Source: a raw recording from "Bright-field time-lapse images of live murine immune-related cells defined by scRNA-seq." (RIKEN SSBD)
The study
The depositors filmed single live mouse cells, then isolated each with an automated cell picker and profiled it by single-cell RNA sequencing, which gave its type. One set covers three cell lines (T cell, leukemia, hematopoietic progenitor); another covers primary blood CD4+ T, CD8+ T and B cells.

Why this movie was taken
It is one of many recordings pairing a live cell's appearance with a sequencing-based identity, and was not chosen for a particular event. This cell was assigned to the hematopoietic progenitor line; the lines were imaged as a mixture (inferred from the file name). No treatment, stimulus or control is recorded; medium, temperature and substrate are unknown. Greyscale bright field, Nikon Ti2-E, 20x objective, one focal plane, no fluorescent marker: brightness is optical contrast and depends on focus. 30 frames, 1 min apart, 0 to 29 min. The 32 x 32 µm crop appears to be re-centred on the cell in each frame (inferred), so travel across the dish cannot be measured. Frames were enlarged 4x from 100 x 100 px (0.08 µm per pixel as shown), with fixed contrast; none were dropped or averaged.

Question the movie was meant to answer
No specific question is stated for this file; in general, what do the outline, size and internal texture of a cell of this type look like in bright field, and do they change over 29 min?

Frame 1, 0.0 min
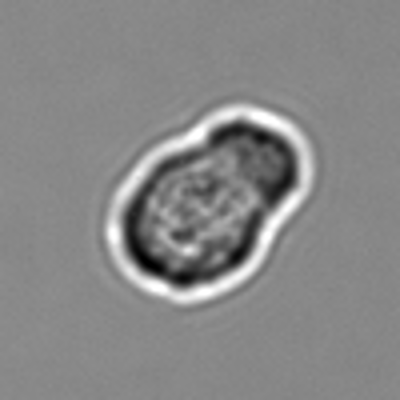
This is a single mouse hematopoietic progenitor-line cell, a blood-forming precursor that normally grows loosely attached or in suspension. Such cells typically have a large nucleus in a thin layer of cytoplasm, bounded by a membrane on a contractile actin-myosin cortex. Cortical tension tends to round the cell; local actin polymerization, or pressure pushing membrane out where the cortex is weak, makes protrusions. The recording asks how stable this outline and internal texture are over 29 min, in a cell later identified by its RNA.

At the start the cell is not round but polarized into two parts, about 16 µm long overall. The main body, roughly 11 µm wide, holds the coarse, granular texture, probably nucleus plus surrounding organelles, which cannot be separated without a label. From one end bulges a broad, smoother lobe beyond a shallow waist. Its scarcity of granules suggests cytoplasm from which the nucleus and larger organelles are excluded, as in the blunt protrusions or large blebs of other leukocytes. The granular interior appears continuous with the lobe's base, favouring one cell, though a small attached neighbour or an unequal division is not ruled out. One frame cannot show whether the lobe is extending, retracting or steady, nor whether it is a front or a rear. The continuous, sharp edge gives no sign of lysis.

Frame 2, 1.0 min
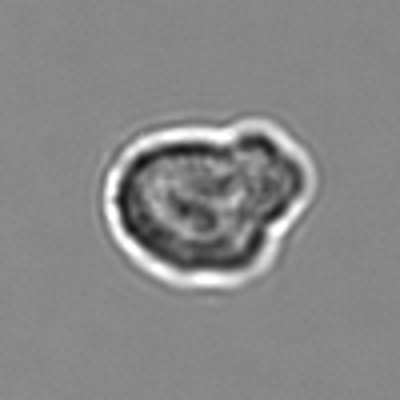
The cell is actively remodelling its cortex: within one minute the smooth, rounded lobe has become smaller and angular, with a small knob on one shoulder and a deeper notch where it meets the body. A change this fast fits actin-myosin contraction and local regrowth of the cortex. In other cells, blebs expand in seconds and then crumple as a new cortex pulls them in over a minute or two. An actin-driven leading edge changing shape is equally possible, and one interval cannot separate them.

Granular texture now reaches into the lobe, so cytoplasm and small organelles have probably moved in, although a focus change could add to this. That continuity further favours one cell over an attached neighbour. The main body has also changed orientation and become more oval, and its interior now shows broad, curved bands, perhaps nuclear contours or folds brought into view by turning. The edge remains intact.

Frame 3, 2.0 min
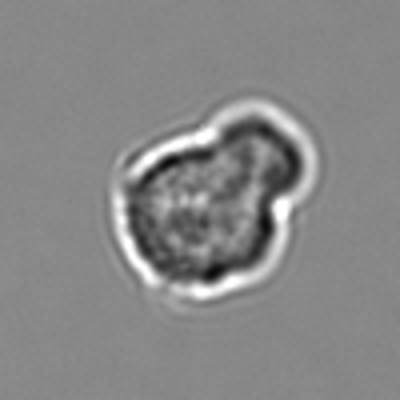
The cell has pushed its lobe out again. The small, angular lobe of a minute ago is now a smooth, rounded dome about 7 µm wide, set off from the body by notches on both sides. The shrinkage seen earlier was therefore one phase of a back-and-forth cycle, not a final withdrawal. Cytoplasm was probably squeezed into this end by contraction of the body cortex, with or without actin polymerization at the lobe's edge. Renewed growth at what appears to be the same end suggests a persistently weaker or more active cortex there, although the cell may also have turned.

The main body is shorter and more angular, which fits contraction. At two places on the side away from the lobe, its edge is faint and irregular, perhaps thin ruffles or small blebs. The broad internal bands have given way to fine granules, so those bands were not a stable nuclear outline in this view; rotation, internal flow or a focus change could explain their loss.

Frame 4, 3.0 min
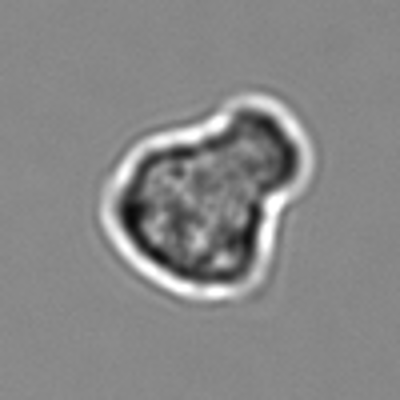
The cell has kept its lobe for another minute instead of pulling it in, and has drawn body and lobe into a more continuous, tapered shape. The lobe is still a rounded dome of about the same width, but the notch on one flank has opened into a gentle slope while the opposite notch stays sharp. The cortex at the waist is therefore probably relaxing or being remodelled unevenly, rather than tightening as a ring, which makes an unequal division less likely.

Fine granules now run from the body into the lobe, consistent with cytoplasm and small organelles flowing in, though refocusing could contribute. A lobe that fills and persists fits a stabilized protrusion, with a rebuilt cortex or actin support, better than a brief bleb, but retraction and regrowth between frames would be missed.

The faint, irregular patches on the far edge have given way to a smooth margin, so any ruffles or blebs there were short-lived.

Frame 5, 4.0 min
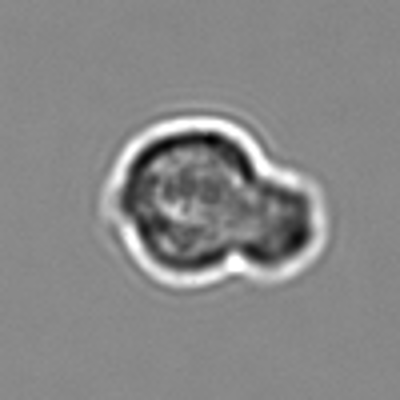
The cell has rounded up its main body while keeping the lobe, so the waist is again indented on both flanks. Cortical tension has probably risen around the body, restoring its curved outline and reversing the tapering of a minute ago. The waist therefore tightens and loosens rather than narrowing steadily. Its neck stays broad, with granular cytoplasm running through, which still does not look like a division furrow.

The lobe now points roughly 60° away from its earlier direction, with the sharper notch still on the same flank. The best rotational match of the body's internal texture is a turn of similar size in the same sense. That favours the whole cell turning, as a loosely attached cell can, over a new lobe replacing the old one. The lobe's tip has flattened and become angular, perhaps through local contraction or actin remodelling.

Opposite the lobe, a small, faint projection interrupts the body margin. It could be a bleb, a ruffle or a trailing attachment, so it does not yet establish a rear.

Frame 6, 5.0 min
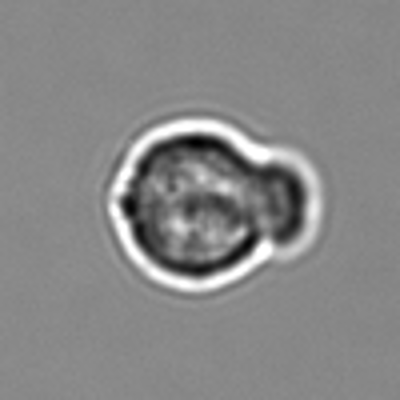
The cell has drawn about a quarter of its lobe back into the body and kept a short, smooth cap. The cap stands about 3.5 µm beyond the waist, compared with roughly 4.5 µm a minute ago, while the body has become rounder and fuller toward that end. The sharper notch now sits closer to the lobe's tip, so the lobe's base has probably merged into the body as its cortex contracted and cytoplasm flowed back.

The angular tip has become a domed cap with a weaker edge, so it may be thinner or at a different height. A faint arc inside runs parallel to its margin. This could be old cortex left behind as membrane bulged beyond it, as in fresh blebs elsewhere, but an optical fringe could look similar.

Opposite the lobe, the faint projection is now a compact, dark knob at a slightly pointed margin. Its persistence in roughly the same place makes a trailing attachment or small rear structure more plausible, though without travel data the cell's polarity remains uncertain.

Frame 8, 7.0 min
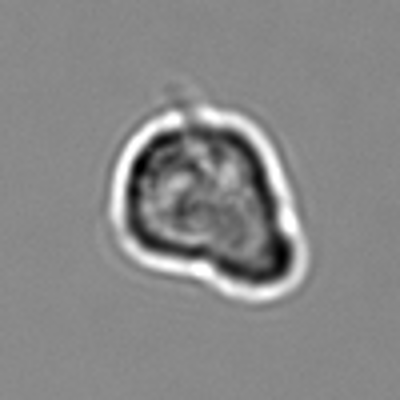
The cell has opened its waist and merged the short cap into a broad, tapered lobe, so the pull-back at 5 min was another phase of the cycle. At 6 min the neck had already widened and the body had become angular; by 7 min the cell is wedge-shaped, with granular cytoplasm reaching close to the lobe's tip. Contraction of the body probably drives this filling while the cortex at the neck relaxes. The tip's edge is now strong, and the inner arc is gone, consistent with old cortex disassembling and new cortex forming, though refocusing could look similar.

On the side roughly opposite the lobe, a faint projection about 2.5 µm long now interrupts the margin. It may be a bleb, ruffle or tether. Lobe and projection are displaced in the same sense, so the cell has probably turned as well as deformed. However, at 6 min that margin was smooth, with a dark spot just inside, which weakens my earlier case for a persistent trailing attachment.

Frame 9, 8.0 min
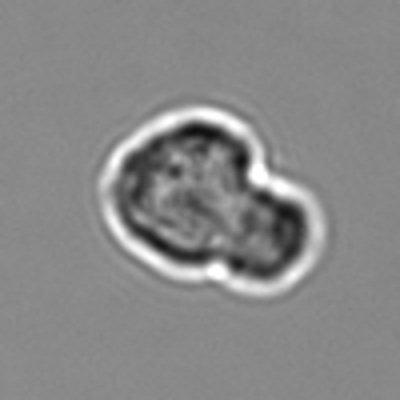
The cell has pushed its lobe out again and tightened the waist, turning the wedge of a minute ago back into two parts. The lobe now reaches roughly 6.5 µm beyond the waist, compared with about 5 µm at 7 min, while the main body looks smaller. This fits body contraction driving cytoplasm into the lobe, though actin growth at the tip could contribute and a tilt could alter both apparent sizes.

One flank, almost straight before, now folds in sharply, so cortex there has probably contracted or been left behind as body and lobe bulged on either side. The neck is still about 6 µm wide, with granular texture running through it, which again argues against a division furrow closing. A faint dark arc lies inside the lobe's tip, possibly old cortex behind newly advanced membrane, or an optical fringe.

The far projection is gone from view, retracted or out of focus, which further weakens the case for a stable trailing attachment.

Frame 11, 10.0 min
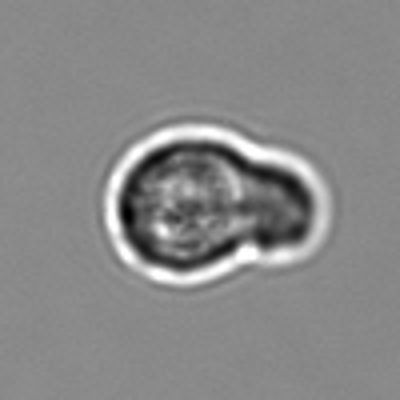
The cell has narrowed its lobe and then broadened part of it again within two minutes, without drawing the tip in. At 9 min the lobe was a slimmer, angular knob covering about a quarter less area than at 8 min, yet its tip stood almost as far from the body. By 10 min it is once more a broad, blunt cap, about 6 µm beyond the waist. Contraction along one flank of the lobe probably returned some cytoplasm to the body without shortening the lobe; its cortex then gave way sideways.

The sharper notch has switched flanks: one side has relaxed to a gentle slope while the other has folded in. Local contraction has therefore probably shifted around the neck, or the cell has rolled about its long axis, so notch position is a weaker orientation marker than I implied at 4 min. The lobe swung by roughly 25° in the last minute and the best match of the internal texture is a similar turn, so turning within the plane also contributes.

A rounded contour about 8 µm across filled the body at 9 min, and an arc of it now seems to cross the base of the lobe. Because this arc does not follow the outer margin there, it may be the nuclear border rather than an edge fringe. The lobe's smoother interior fits a nucleus held back in the body, though focus also changed.

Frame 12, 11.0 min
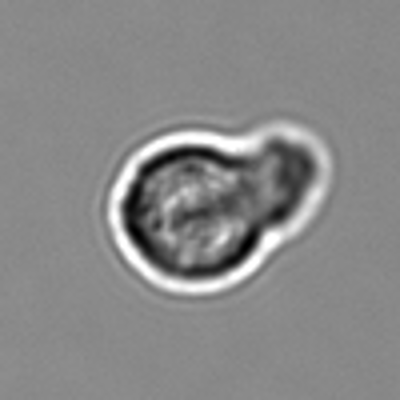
The cell has kept its lobe extended for another minute but reshaped it, so that it now leans to one side. Both waist notches have shifted around the body by roughly 15° in the same direction, so part of this swing is probably the whole cell turning. The lobe has also changed form: the flank that sloped gently is now a clear hollow, with the lobe's shoulder bulging out beyond it, while the sharp notch opposite has become shallower. The cortex has therefore probably given way on one side of the lobe and tightened at its base, though rolling of the cell could contribute.

The lobe's edge is weaker at the bulging end, suggesting a thinner or differently focused margin. A paler band crosses its interior, but one frame cannot identify it. The neck stays broad, with no furrow closing.

The main body is rounder, and its texture has rearranged. The arc I proposed as a nuclear border at 10 min is no longer distinct, so that identification remains unconfirmed.

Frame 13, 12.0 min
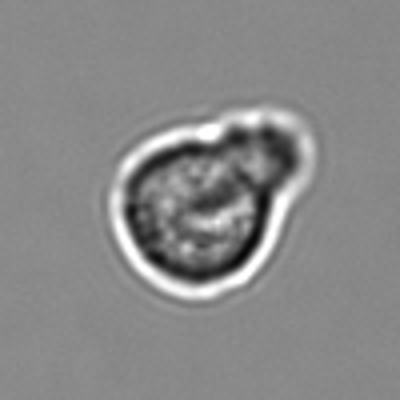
The cell is drawing its lobe partly back into the body. The lobe now stands about 5.5 µm beyond the waist, compared with roughly 6.5 µm at 11 min, while the body has become broader and fuller next to it. Contraction of the lobe's cortex has probably returned cytoplasm to the body. In support, the hollow flank has partly filled and its smooth shoulder is now scalloped into two small bumps, as when a regrown cortex crumples slack membrane, though small new blebs could look similar. The far tip remains rounded and its edge weak, so retraction is uneven.

The lobe has also swung by nearly 20° around the body, probably by some mixture of turning and reshaping.

A short dark line now runs inward from one notch across part of the lobe's base, continuing the body's curve. It could be old cortex, a membrane fold or the nuclear border. It does not cross the whole neck, and granular texture still passes beside it, so there is no evidence of division.

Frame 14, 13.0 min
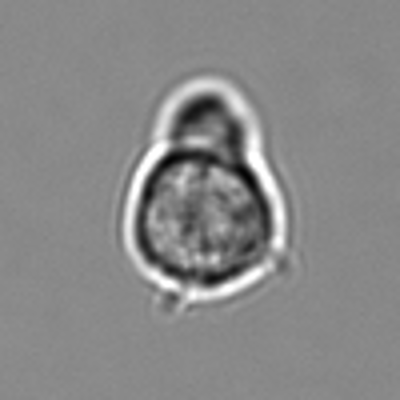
The cell has smoothed its lobe into a dome without pushing it measurably farther out, so the partial withdrawal has stopped more than reversed. The crumpled flank is gone and the granular texture has largely left the lobe, as expected if pressure re-inflated slack membrane with fluid cytoplasm; a shift in height could also hide the granules. The lobe has also swung by about 50° around the body, most simply by the whole cell turning, though a new bulge beside the old one is possible.

A dark arc now closes almost the entire base of the lobe, continuing the body's curve. The short line at 12 min may have been part of it. Midway across the base, the arc is nearly as dark as the lobe's free edge and carries a bright fringe on its lobe side. That favours the body's edge overlapping a lobe at another height, over a thin sheet of old cortex or the nuclear border, though neither is excluded. The arc weakens my earlier argument from continuous granules against division, but the outer waist has not narrowed to match.

Two small, faint projections have appeared on the side opposite the lobe, probably blebs, ruffles or tethers. Their return there hints at a polarized cell without establishing a rear.

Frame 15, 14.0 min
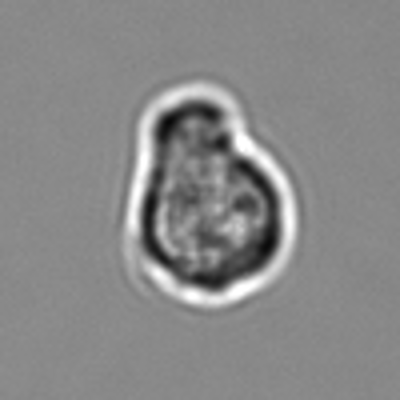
The cell has reopened the base of its lobe in view, with granular cytoplasm continuous into it. The dark arc that nearly closed the base at 13 min is gone, and fine texture now runs from the body almost to the tip. If the arc was the body's edge overlapping the lobe, the two parts have come to lie more nearly at one height. Old cortex disassembled as new cortex formed, or a nuclear border moving out of view, remains possible. A division boundary is now unlikely, so the continuity argument I weakened at 13 min regains force.

The lobe is shorter on its notched side, about 4.5 µm against 5.5 µm, and its other flank runs almost straight into the body. Cortical tension has therefore probably relaxed on one side of the neck and stayed high at the notch.

Both projections opposite the lobe have gone, leaving a slightly scalloped margin with a faint fringe, perhaps a thin ruffle. A round dark spot nearly 2 µm across now lies in the body, possibly a vesicle or an organelle brought into focus.

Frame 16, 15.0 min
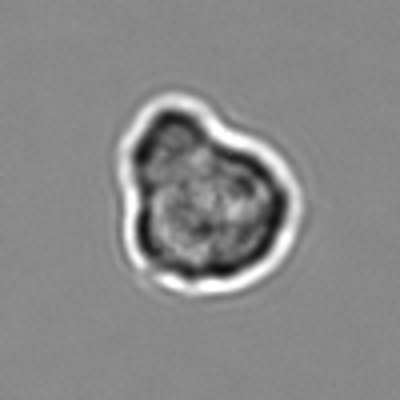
The cell has shortened by about 1 µm along its axis and widened its body, while keeping the lobe as a blunt cone about 4.5 µm beyond the waist. Cortical tension probably redistributed around the neck: the sharp notch has relaxed into a broad hollow, while the flank that ran nearly straight now dips slightly. The neck remains about 6.5 µm wide, with texture continuous through it, so this is another reshaping of the waist and not a closing furrow.

The round dark spot persists, which makes it more likely a real vesicle or organelle than a momentary focus effect. It and the lobe have both shifted around the body in the same sense, each by roughly 15-25°. This shared movement supports whole-cell turning better than the outline alone could, although internal flow might also carry the spot.

The margin opposite the lobe is still scalloped, and its faint fringe has shrunk to a small interruption, consistent with a ruffle or bleb retracting.

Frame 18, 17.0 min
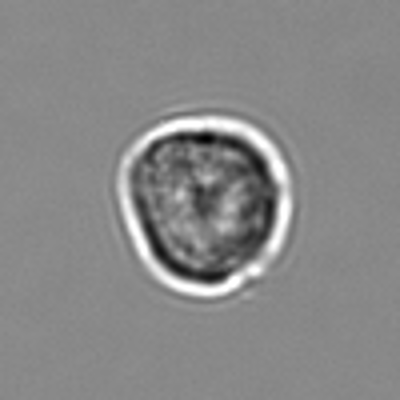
The cell has lost its two-part shape for the first time, becoming a single, nearly round body within a minute. At 16 min the lobe still stood out: one notch had sharpened, and granular contents ended at a curved border, leaving the lobe smoother. By 17 min both notches are gone, overall length has fallen from about 16 to 13.5 µm (measured to the middle of the edge fringe), and projected area has fallen by nearly a tenth. Contraction of the lobe's cortex, together with release of tension at the neck, probably let cytoplasm flow back. Alternatively, the cell may have rolled so that the lobe points along the viewing axis. If this is true retraction, it is strong evidence against a neighbour or division.

A blunt corner with a weaker edge remains toward the former lobe, about 40° further round in the sense in which the lobe had mostly been swinging since 8 min. Roughly opposite, a small new notch and faint projection may be a bleb or tether, though the margin there was smooth at 16 min. The dark spot blurred and can no longer be followed, so its identity as a vesicle remains uncertain.

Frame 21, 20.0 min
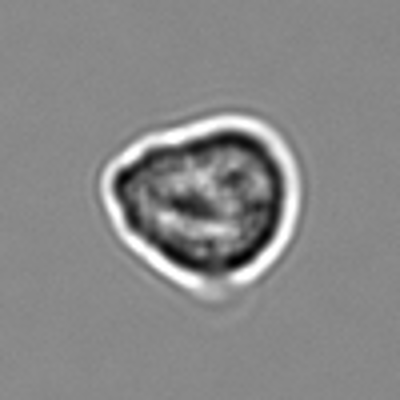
The cell has finished rounding up and then pushed out a lobe again, so the loss of its two-part shape was temporary. At 18 min it was a nearly perfect disc with a continuous edge, as even cortical tension would produce. By 19 min a short cap with a weak edge had bulged near the former blunt corner; a pale band with patchy dark contents behind it crosses its base. That layering could be membrane advancing past old cortex, or simply a thin cap at another height. By 20 min texture fills the cap and its edge is strong, giving a tapered wedge about 15 µm long. This probably reflects cortex rebuilding and cytoplasm flowing in, with or without actin growth.

The cap emerged only about 20° beyond the corner left at 17 min, in the sense in which the lobe had been turning. Renewed growth of the same pole is therefore plausible, although no landmark bridges the rounded stage. A dark band inside the body kept a similar direction from 18 min, perhaps a nuclear fold or groove. It favours true regrowth over the cell rolling during the last two minutes.

A faint projection reappeared at 19 min and now lies about 30° further round the margin, while the lobe barely turned. Whether it slid or was replaced, it does not mark a fixed rear.

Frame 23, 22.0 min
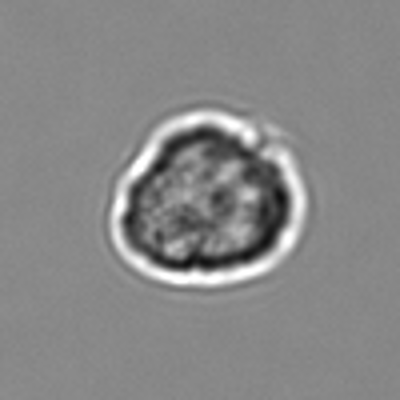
The cell has blunted its wedge into a broad, rounded lobe, probably as cortical tension relaxed at the narrow tip and cytoplasm spread sideways. At 21 min the tip was kinked on one side, with a dark arc just inside it, suggesting local crumpling or a small bleb beyond older cortex. By 22 min the point is gone and granules fill the lobe. Only one flank retains a shallow hollow, and overall length has barely changed, so this is mainly redistribution rather than full retraction.

The projection seen at 20 min had gone by 21 min. A sharp notch with a faint projection now interrupts a different part of the margin, roughly opposite the lobe, favouring a new bleb, ruffle or tether over the sliding I allowed earlier.

The internal dark band persisted at 21 min, then broke into diffuse granules, while a round dark spot now lies nearer the centre. Refocusing, rolling or internal flow could explain both, so the band is a less reliable nuclear landmark than I suggested.

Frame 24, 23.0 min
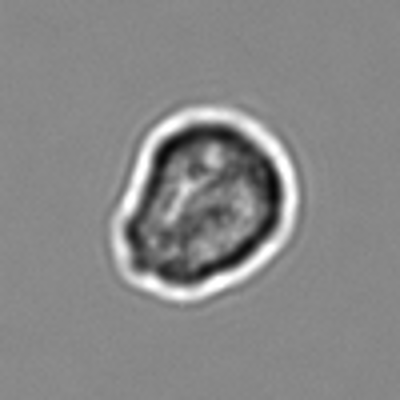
The cell has drawn its broad lobe out into a narrower, blunt stub whose tip stands almost 1 µm farther from the body's centre than a minute ago. Cytoplasm has probably been pushed into this end as the flanks of the lobe tightened. The body is no smaller and its far side is now rounder. The stub's end is dented into two low bumps, which could be two small new blebs, or membrane crumpled by a contracting cortex as I suggested at 12 min; growth of the stub makes the first slightly more likely. Overall length is still about 15.5 µm and the base is broad and granular, so cytoplasm was redistributed within the cell.

The lobe has swung by roughly 20° around the body. The best match of the internal texture is a turn of about 25° in the same sense, though that match is weak, so whole-cell turning probably contributes.

The notch and projection opposite the lobe are gone, leaving a smooth margin: another structure seen in only one frame.

Inside, paired pale and dark lines now run obliquely toward the lobe, perhaps a nuclear fold or border. The central dark spot cannot be matched confidently, so turning or refocusing has changed which contents are visible.

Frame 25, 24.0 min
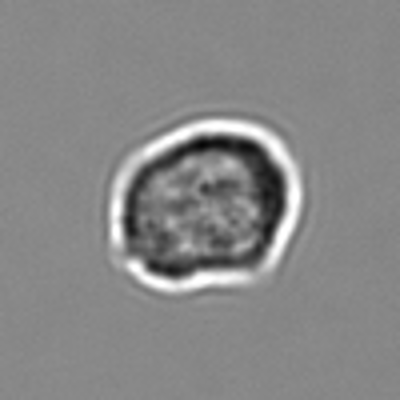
The cell has merged most of its stub into the body, giving a broader, many-cornered outline with no clear waist. The hollow on one flank has filled into a smooth bulge that has absorbed one of the stub's two bumps. The other bump survives as a low swelling beside a now sharp notch. Cytoplasm has probably spread sideways as cortex on that flank relaxed, while local contraction deepened the dent between the bumps. Overall length has hardly fallen, so this is again mainly redistribution, although rolling could contribute.

The opposite flank has flattened and dips slightly, ending in a new corner with a weak edge. That corner may be a small bleb or ruffle, or a place where cortical tension changes.

The paired internal lines have given way to fine granules and a small dark spot, which weakens my suggestion of a nuclear fold or border; turning, internal flow or refocusing could explain their loss. The cell remains without a closing furrow or sign of lysis.

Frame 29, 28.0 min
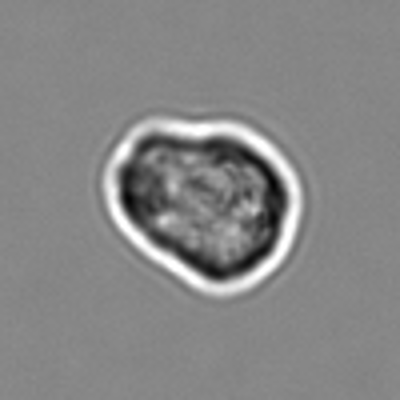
The cell has absorbed its old lobe and then formed a broad new shoulder, completing another rounding and protruding cycle. At 25 and 26 min the surviving swelling remained as a low, broad lobe beside one hollow, with the sharp dent of 24 min smoothed away. By 27 min the hollow had gone and the outline was nearly oval, probably because cortical tension evened out. Within the next minute the cell became slightly narrower with little change in length, about 15 µm. One flank dipped and the opposite flank straightened, as expected if uneven cortical tension drove cytoplasm toward one end.

The new lobe lies roughly 80° round from the old one, against the sense in which the lobe had mostly swung since 8 min. A dark spot about 2 µm wide, possibly a vesicle or nucleolus, kept its place at 26 and 27 min, so the old lobe was probably absorbed without much turning in the plane. The spot then disappeared from view, perhaps through turning or refocusing, so for the last minute whole-cell turning and a new protrusion site cannot be separated. A fixed weak cortex is less certain.

A faint projection, again opposite the lobe, appeared only at 25 min.

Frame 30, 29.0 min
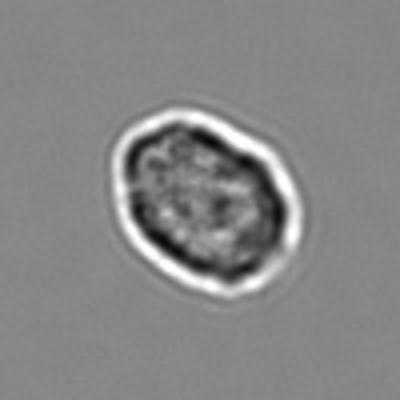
The cell has spread its new lobe into a broader, blunt end and partly released the dip on one flank, so the fresh protrusion is already merging with the body. Overall length rose slightly, from about 15 to 16 µm, so cytoplasm has been redistributed along the cell as cortical tension evened out on that flank, and not withdrawn. The dip has also shifted about 30° around the body in the same sense as the lobe, which fits turning. However, the opposite flank has gone from nearly straight to gently convex without a matching swing, so reshaping must contribute.

At the end opposite the lobe, the margin is weak beside a small kink, perhaps a low bleb or ruffle. A dark spot about 1.5 µm across is visible near the centre, but cannot be matched confidently to the one seen at 27 min.

Over 29 min, the cell's outline and visible texture changed repeatedly, with neither a closing furrow nor lysis. Repeated cortical contraction and relaxation probably drove this, but bright field cannot separate pressure-driven blebs from actin-driven protrusions.

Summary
This hematopoietic progenitor-line cell repeatedly deformed, probably as contraction of its actin-myosin cortex raised internal pressure and pushed cytoplasm out where the cortex yielded; actin polymerization may have contributed. At 0 min it had a granular body and a smoother lobe. Until 16 min the lobe persisted: it shrank (1, 5, 12 min), re-extended (2, 8 min), or narrowed and smoothed without changing reach (9, 13 min), while the waist tightened and loosened without closing. At 17 min the two-part shape disappeared, and by 18 min the cell was almost a disc, as even cortical tension would produce. A capped lobe emerged at 19 min and became a filled wedge by 20 min. Broader, shallower shapes followed, with a near-oval outline at 27 min and a new shoulder at 28 min that was merging into the body by 29 min.

The cell also turned in the plane. From 7 to 26 min the lobe's direction moved about 280° around the body, mostly in one sense. Between 3 and 16 min the best rotational match of the body's internal texture usually agreed with the lobe's swing, so this was largely whole-cell turning and not new sites arising in sequence. The 19 min lobe lay only about 20° beyond the corner left at 17 min, so one persistent protruding pole is plausible until 26 min; the last shoulder, about 80° back, may be a different site.

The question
The movie answers partly. For this one cell, the outline clearly changes within minutes: two-part at 0, 5 and 12 min, nearly round at 18 min, wedge-shaped at 20 min and blunt oval at 29 min. Measured to the middle of the edge fringe, length was 16-18 µm until 14 min, about 13.5 µm at 17-18 min, and 14.5-16 µm afterwards. Projected area averaged about 154 µm² early, 135 µm² when round and 144 µm² later. That fits a rounder shape and need not mean lost volume, which one focal plane cannot give. Internal texture stays granular, while bands, arcs and spots come and go; turning and refocusing prevent secure identification of nucleus or organelles.

Three other recordings of this line vary widely: one cell stays compact with low bumps, one elongates strongly and later carries a stalked knob, and one carries a narrow-necked knob that swings round and is lost late. One T-line cell stayed nearly round, and one leukemia-line cell kept a round body with thin protrusions. These few cells suggest that a mobile outline is common in this line but cannot define the type.

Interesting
First, a dark arc crossed the lobe's base at 13 min and was gone a minute later, when texture ran into the lobe; a fainter layering appeared under the new cap at 19 min. The 13 min arc was nearly as dark as the free edge, which favours the body's edge overlapping a lobe at another height over old cortex behind a bleb. Confidence is moderate for the sequence and low for the cause. Labelled actin, membrane and nucleus, filmed every second in three dimensions, would test it.

Second, faint projections or breaks in the edge recurred on the half of the cell away from the lobe. At nine times from 2 to 25 min (2, 4, 7, 13, 17, 19, 20, 22, 25 min) they lay about 105-165° from it, even as the lobe swung around. Most were seen for only a frame or two. This suggests a polarized cell, with blebs, ruffles or tethers at one end. Cultured human CD34+ progenitors do form an actin-rich front and a rear uropod [PMC2794375], but without travel data neither end here can be named. Confidence is moderate for the pattern and low for its identity; uncropped tracking with membrane, adhesion and uropod markers would help.

Third, the narrow-waisted lobe did not return after 17 min; later lobes were broader and shallower. Contractility may have fallen, or the cell may have rolled. Confidence is moderate for the shape difference and low for the cause. Longer three-dimensional films with a myosin reporter, with and without myosin or Arp2/3 inhibition, would test it.

